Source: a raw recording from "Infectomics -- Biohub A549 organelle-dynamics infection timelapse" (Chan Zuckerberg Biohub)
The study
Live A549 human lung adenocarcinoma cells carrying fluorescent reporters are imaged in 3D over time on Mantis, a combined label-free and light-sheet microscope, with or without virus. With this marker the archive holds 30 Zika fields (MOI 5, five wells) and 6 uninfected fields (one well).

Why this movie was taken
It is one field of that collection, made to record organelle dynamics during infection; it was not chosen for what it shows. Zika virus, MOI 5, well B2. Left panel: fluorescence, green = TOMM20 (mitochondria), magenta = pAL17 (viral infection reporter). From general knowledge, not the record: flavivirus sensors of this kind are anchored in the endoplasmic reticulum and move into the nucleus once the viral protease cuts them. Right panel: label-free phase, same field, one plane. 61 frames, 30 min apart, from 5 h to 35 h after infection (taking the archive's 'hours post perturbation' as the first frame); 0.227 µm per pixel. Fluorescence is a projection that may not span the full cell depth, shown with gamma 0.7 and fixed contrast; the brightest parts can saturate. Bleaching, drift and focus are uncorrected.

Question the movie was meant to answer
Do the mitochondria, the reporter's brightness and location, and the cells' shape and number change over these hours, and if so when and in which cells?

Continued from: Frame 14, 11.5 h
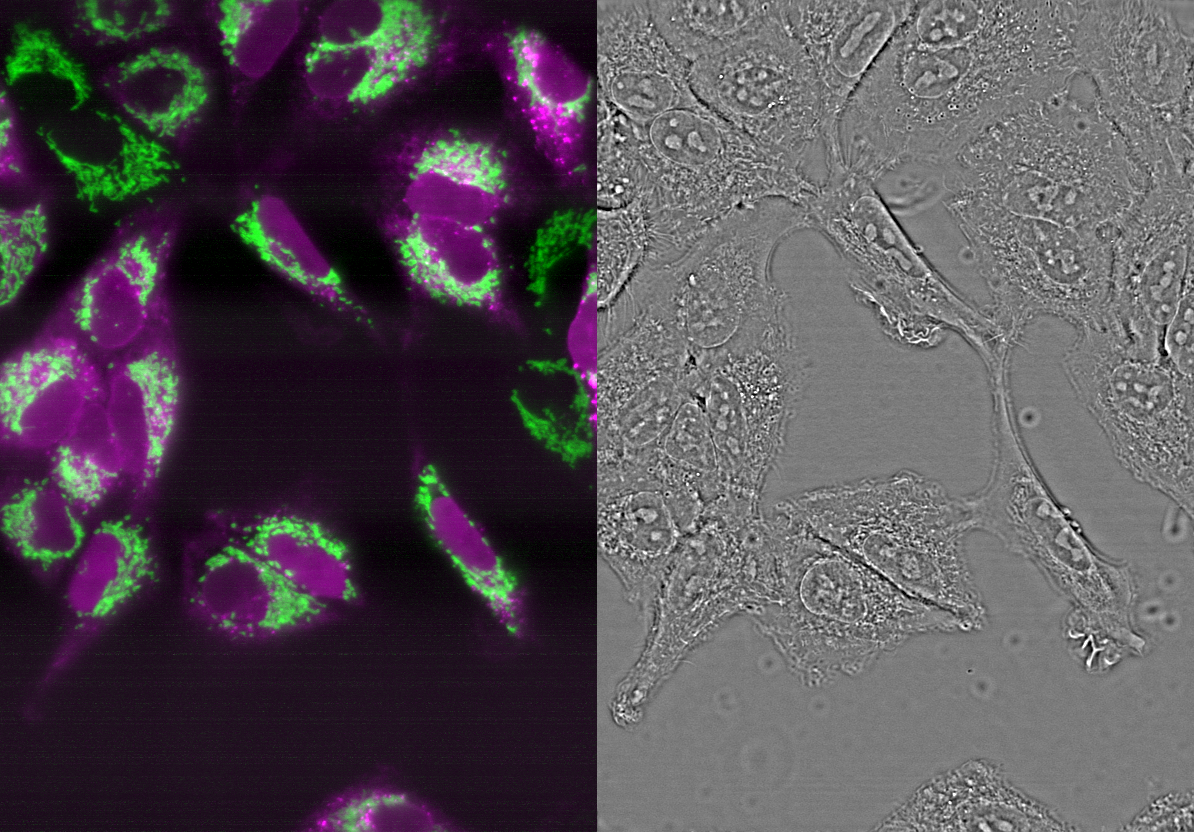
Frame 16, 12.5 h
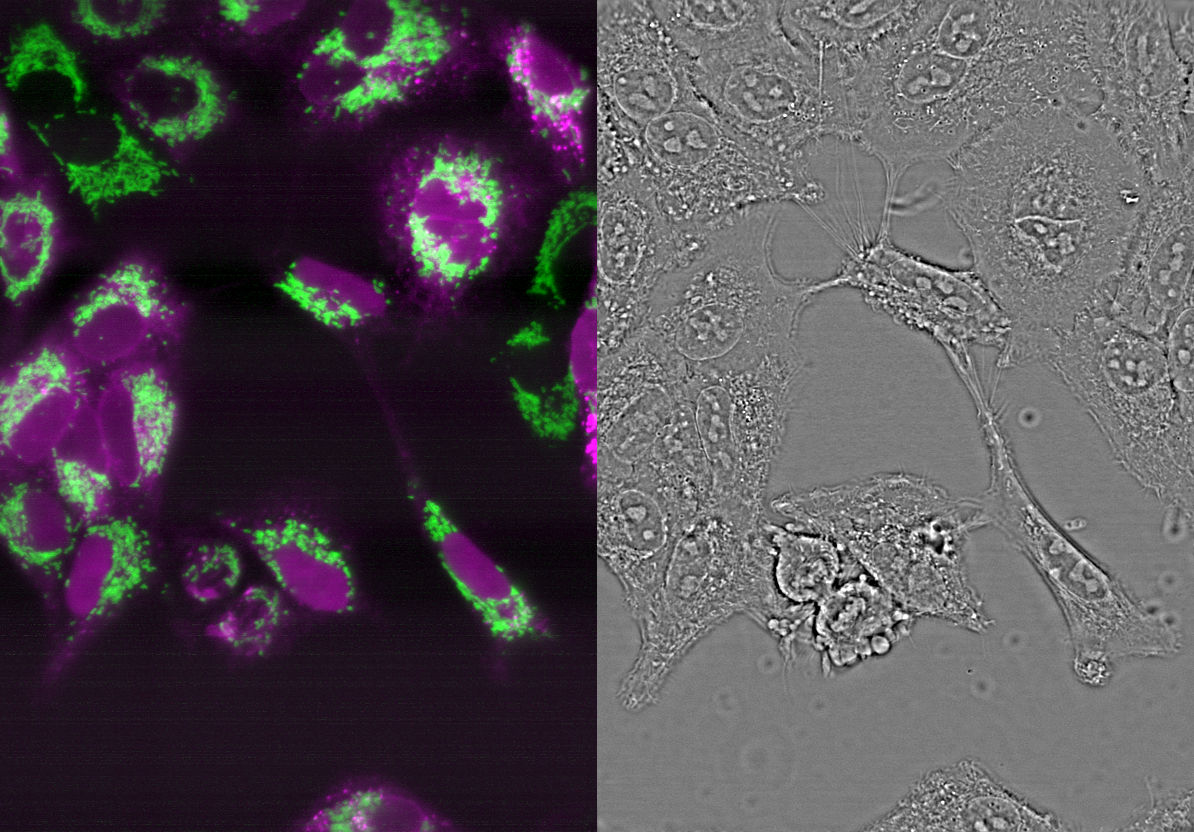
Cell division resumes at 12.5 h. The left cell of the pair beside the stretched cell rounds up by 12.0 h, held by retraction fibres, with short mitochondria and patchy reporter around a darker centre. By 12.5 h it has become two blebbing daughters that share the mitochondrial pieces. Mitosis explains this reporter change. Its sister stays flat and nucleated.

The upper central cell pulls away from the upper island, trailing a fan of retraction fibres, and shortens toward the right-hand strand. Actomyosin probably contracts faster than its rear adhesions release.

The two newest daughters now have nuclei pressed together within one flat sheet, ringed by mitochondria. Phase shows a sharp line only where the nuclei touch, with no cell border continuing beyond it. I read this earlier as renewed adhesion, but failed cytokinesis giving one binucleate cell is also possible.

Two cells that are not dividing, the stretched cell and the lower cell of the left island, now hold most of their reporter in the nucleus and little around their mitochondria, while island neighbours keep darker nuclei outlined by reporter-bearing membrane. Slow protease release is possible, but the nuclear level has barely changed, so the switch is not yet convincing.

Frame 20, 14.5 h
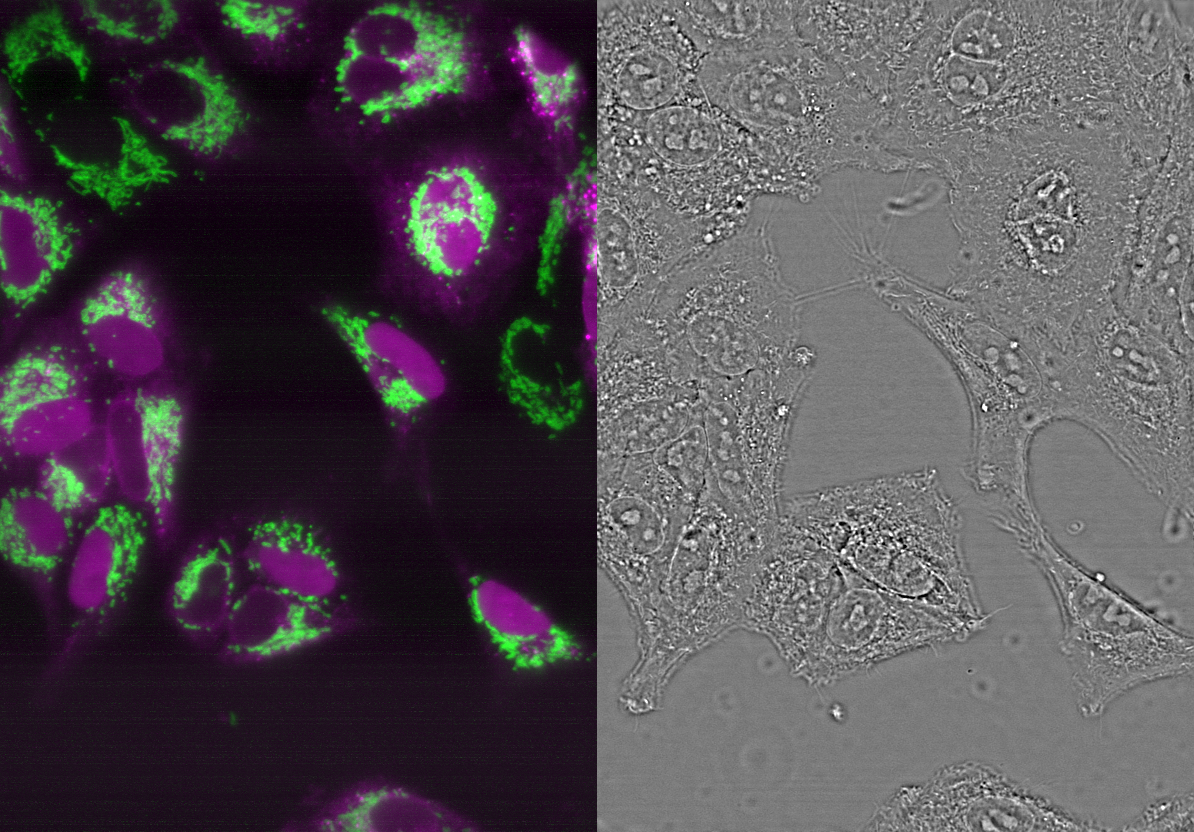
Reporter now gathers in the nuclei of cells that are not dividing, and release by the viral protease is the likeliest reason. The upper central cell's nucleus brightens by about a third between 13.5 and 14.5 h, and a cell at the outer edge of the left island brightens similarly from 12.0 h. The stretched cell keeps a filled nucleus above a nearly empty cytoplasm. Other left-island cells retain dark nuclei outlined by reporter, so the change is cell by cell and not general brightening. Most nuclei in uninfected fields of this experiment stay darker than the cytoplasm around them.

The newest daughters complete mitotic exit quickly. By 13.0 h they have lost their blebs, flattened and re-formed nuclei; by 14.5 h their mitochondria form longer crescents beside each nucleus, consistent with renewed fusion. Their nuclear reporter stays below that of their undivided neighbour, whose mitochondria look shorter and more scattered and whose perinuclear cytoplasm turns coarse in phase.

In the right-hand strand, the paired nuclei stay inside one increasingly compact mitochondrial ring with no visible cell border, which strengthens the case for failed cytokinesis. The upper central cell loses its fan of retraction fibres and settles against the strand, while the stretched cell advances into a broader lamella.

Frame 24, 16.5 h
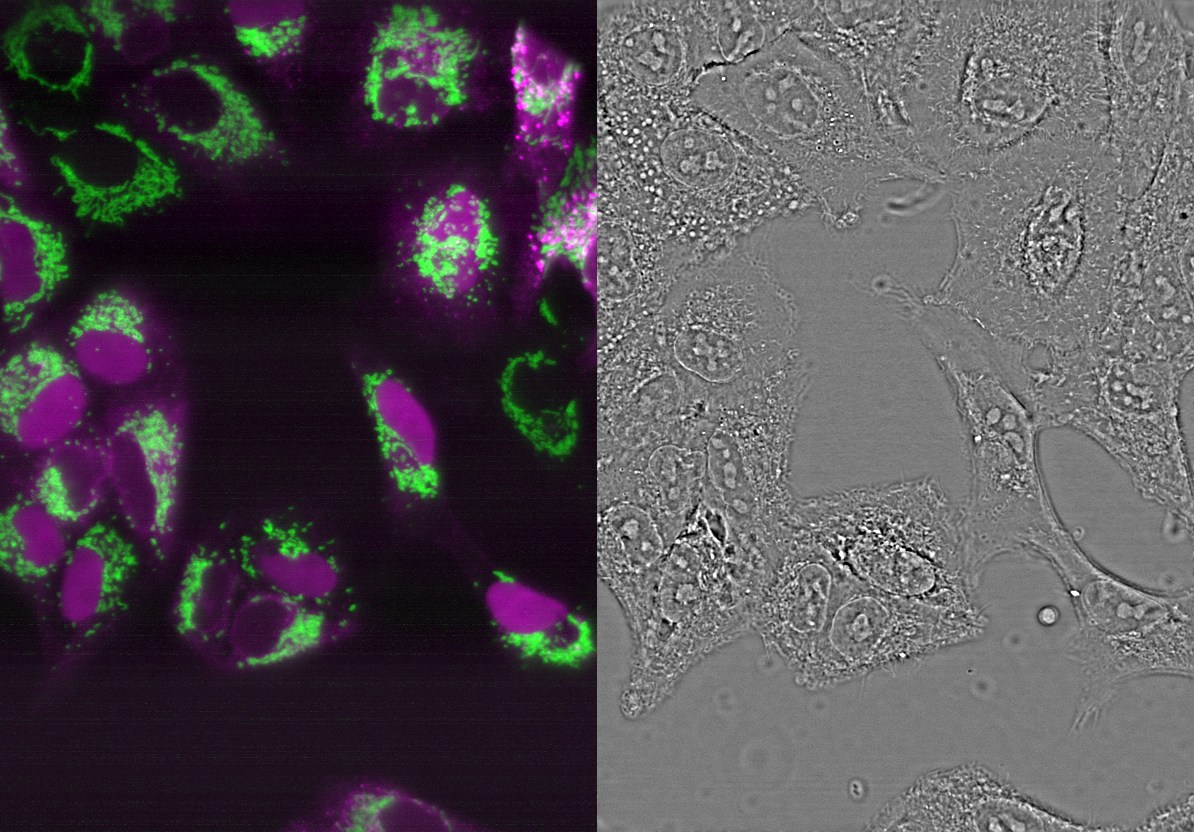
Mitochondria in the binucleate cell of the right-hand strand fragment while it stays flat, so mitosis does not easily explain it. Its thick, networked ring at 14.5 h breaks from 15.5 h into short pieces and small loops that spread over both nuclei. Excess Drp1 fission, reduced fusion or stress could do this, and infection is possible. The overlying mitochondria make its nuclear reporter hard to judge.

The nuclear switch spreads through the left island without any division. Its top cell's nucleus is about 40% brighter at 16.5 h than at 13.5 h, a small lower cell follows, and both lose cytoplasmic reporter, while two neighbours keep dark, outlined nuclei. Uninfected nuclei dim over these hours, so protease release now fits better than flattening or baseline leakage.

In the upper right corner, bright cytoplasmic reporter spots multiply in one cell and appear in a second by 16.0 h, partly because these cells move into view. Clustered ER or vesicles fit better than cleavage there.

The upper central cell, its nucleus still filled, moves toward the stretched cell, and they join through a broad bridge by 16.0 h while the stretched cell's front retracts onto fibres. No cell dies.

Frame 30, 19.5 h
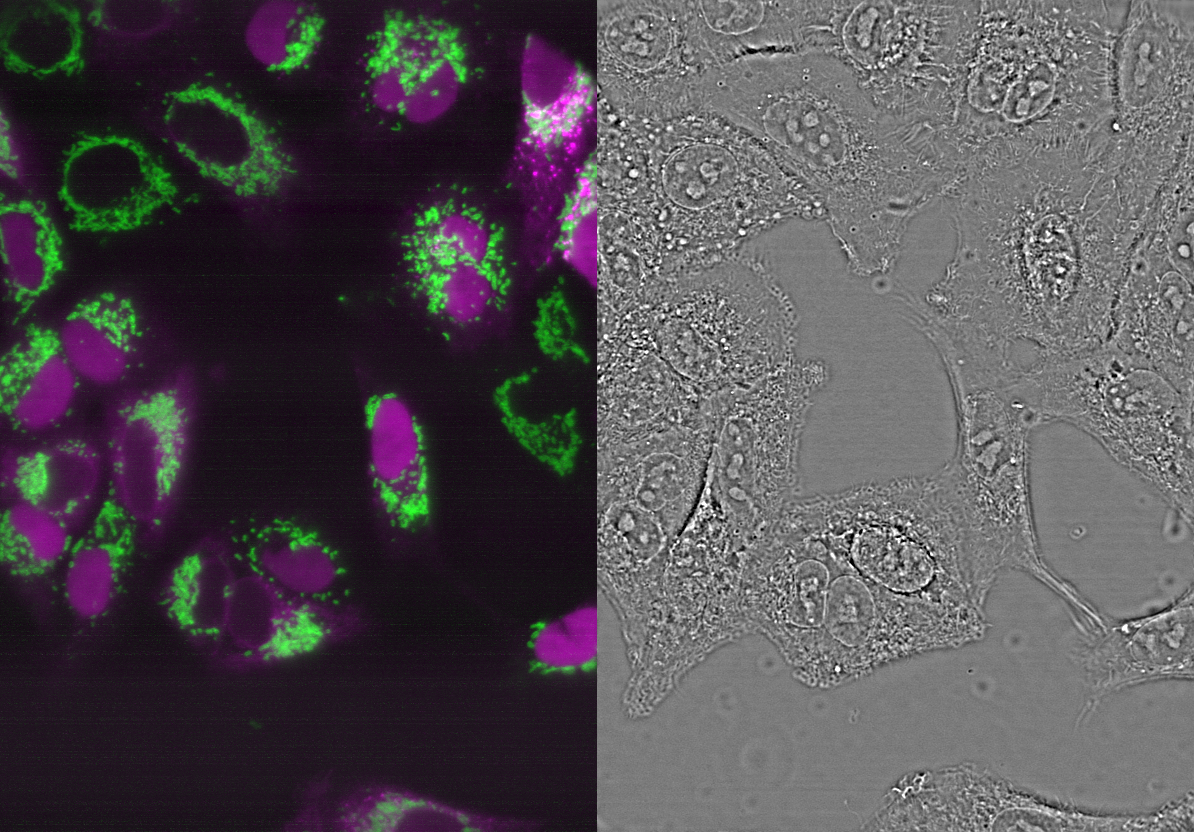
The nuclear switch is now well established in several cells, with no mitosis to explain it. The spindle cell's nucleus holds about four times the reporter of its cytoplasm, the stretched cell's at least as much, and the small lower cell of the left island has become one of the brightest there. Their unswitched neighbours keep dark nuclei outlined by reporter. In the upper right corner, the spot-rich cell shows a smooth, reporter-filled nucleus by 19.5 h, and its neighbour at the field edge shows one too. Both keep bright cytoplasmic reporter, so any release there is incomplete, and both nuclei partly moved into view.

The binucleate cell's mitochondria stay short and scattered for three hours, ruling out a brief fission episode. Its two nuclei become clearer as mitochondria shift aside, so uncovering could explain some of the signal. The flat cell above it also reveals two closely paired or lobed nuclei and has shorter mitochondria. Mitochondria in the switched cells of the left island also look shorter and sparser than in their unswitched neighbours.

The spindle and stretched cells draw apart, their bridge thinning to taut strands, probably under actomyosin tension. Reporter-poor cells keep networked mitochondria but cannot report infection. No division or death is visible.

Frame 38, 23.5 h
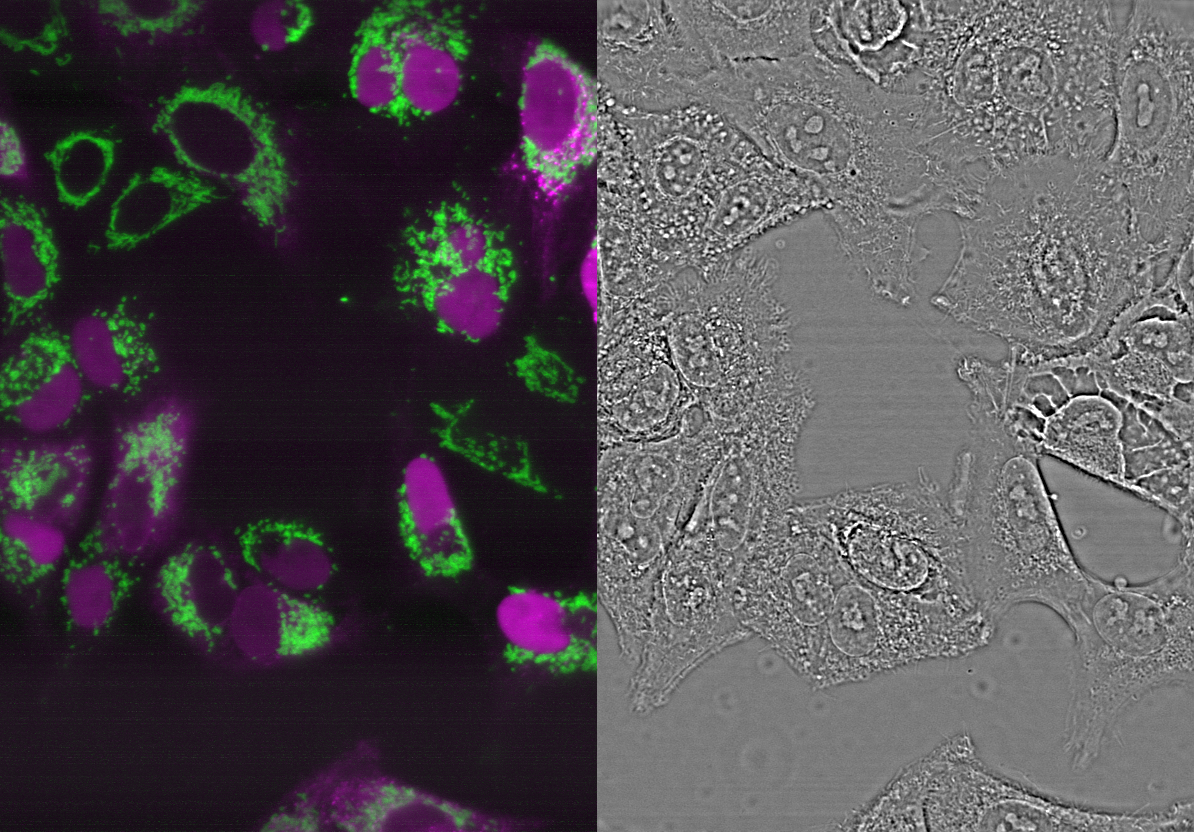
A reporter-poor cell at the right margin fills with vacuoles, while other cells still cycle. From about 20.5 h clear rounded compartments separated by thin septa open around its nucleus, then enlarge and merge by 23.5 h; the cell stays spread, which favours vacuolation over simple retraction. Its mitochondria are squeezed into a dim, dotted band. Zika infection causes such cytoplasmic vacuolation, with paraptosis-like death, in other cells (PMC7508361), but this cell cannot report infection.

Another reporter-poor cell, in the upper left, rounds up at 22.0 h, and by 23.0 h its two daughters carry ringed mitochondria, flat and nucleated by 23.5 h.

The spindle cell gains a round, mitochondria-poor zone against its strongly reporter-filled nucleus at 21.0 h, which persists. In other A549 infections, Zika replication vesicles and altered ER cluster on one side of the nucleus at the microtubule-organizing centre (PMC13288479); a Golgi or centrosome region alone would look similar.

Nuclear reporter keeps rising in the lower-right (formerly stretched) cell and appears in the two-nucleus cell at the top. The upper-right cell's cytoplasmic spots diminish while its nucleus stays filled, compatible with continued release. Several left-hand nuclei that switched earlier now dim.

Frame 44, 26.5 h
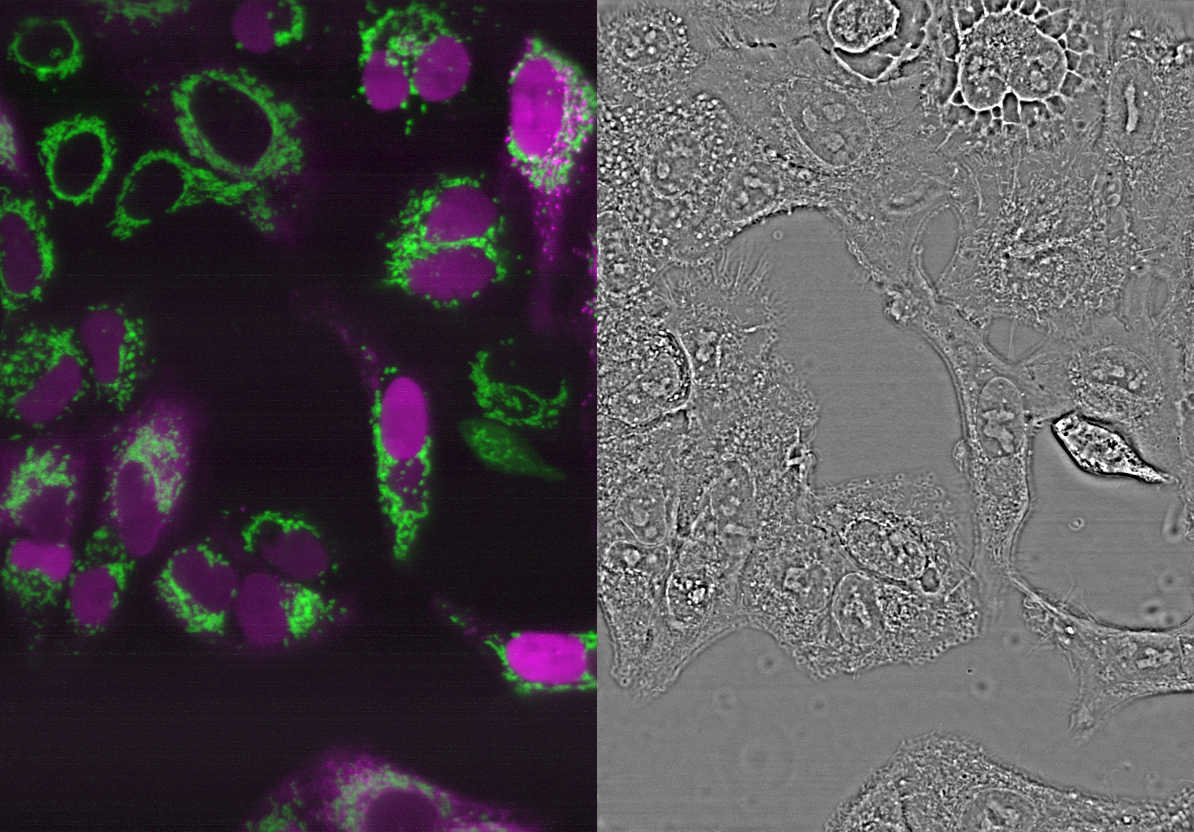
The vacuolated reporter-poor cell at the right margin now collapses and is probably dying. It still has large clear compartments at 24.5 h, is a blebbing ball by 25.0 h, and by 25.5-26.5 h has shrunk to a dense angular body with no daughters, so mitosis is unlikely. Its few mitochondria lie in a diffuse TOMM20 haze, perhaps because outer-membrane integrity is failing, though shrinkage also concentrates signal. Infection remains untestable here.

The flat two-nucleus cell at the top begins the same course from 25.0 h: small clear compartments appear along one side, then spread around its edge with septa between them, and its mitochondria draw in between its reporter-filled nuclei. A smaller top-edge cell, also with nuclear reporter, already had such a rim. Because the compartments enlarge while the cells stay spread, swelling vacuoles fit better than retraction, as in the Zika-induced vacuolation described in other cells (PMC7508361).

The upper-right cell's nucleus brightens by roughly two-thirds without division, and the lower-right cell's also rises, which strengthens protease release. In the binucleate cell, mitochondria regroup around and between the nuclei, so their scattering was at least partly reversible. The spindle cell lengthens, keeping its mitochondria-poor zone.

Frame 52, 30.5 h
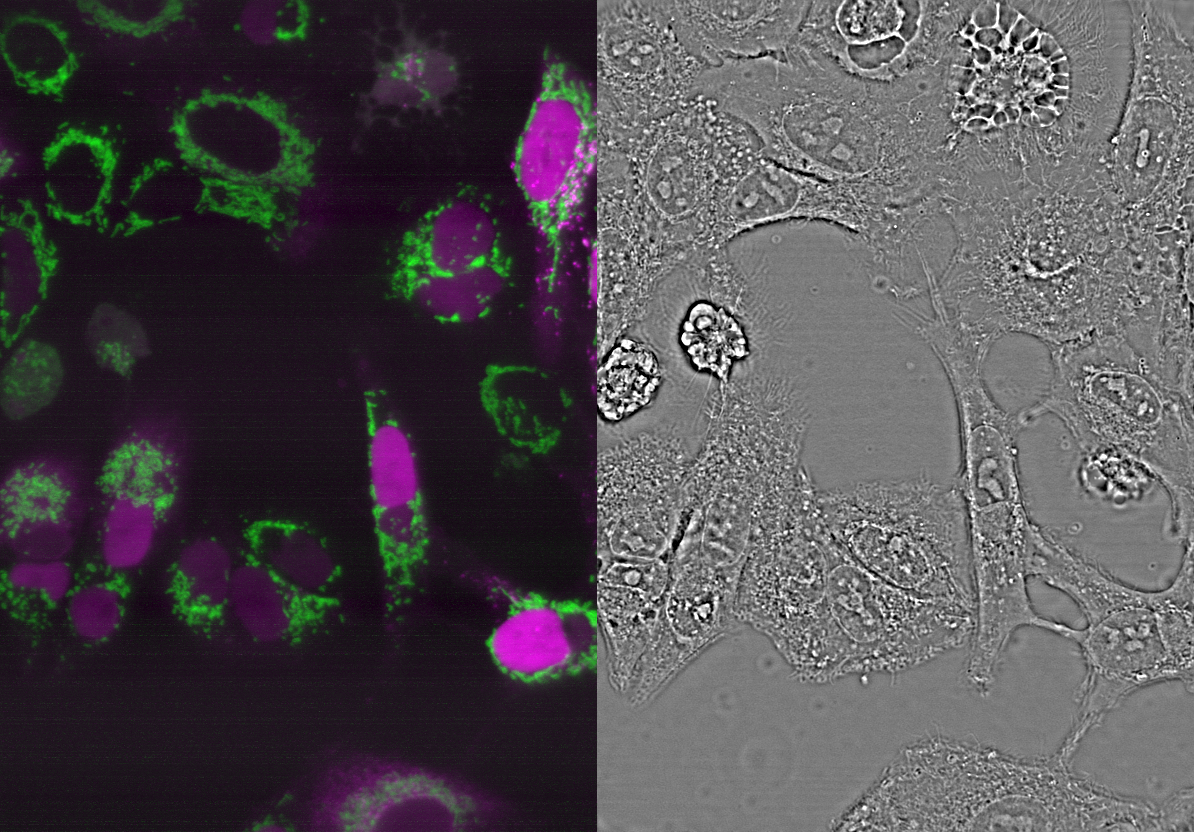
Cell death now spreads to cells that carry reporter, and all three that die had already shown nuclear reporter. A left-island cell whose nucleus filled at about 14-16 h, flat with a clear rim at 26.5 h, is a blebbing ball by 27.0 h; its neighbour, which switched soon after, stays flat until 29.0 h and collapses by 29.5 h. In the two-nucleus cell at the top, the clear compartments enlarge to 29.5 h, then the cell shrinks into a foamy body by 30.0 h. Vacuolation therefore precedes death, which fits Zika's paraptosis-like killing in other cells (PMC7508361) without proving it.

Nuclear reporter had been fading in these cells for hours before they collapsed, and TOMM20 then turns dim and diffuse, probably as membranes leak. The earlier corpse at the right margin loses most of its TOMM20 too.

The brightest reporter cells survive, so brightness at one moment does not predict who dies next; a dim nucleus may belong to a cell that switched long ago. The spindle cell and the lower-right cell both carry a round mitochondria-poor zone against the nucleus, perhaps remodelled ER. One left-hand nucleus, dark until now, brightens by 30.5 h without division, its short mitochondria clustered on one side, consistent with protease release.

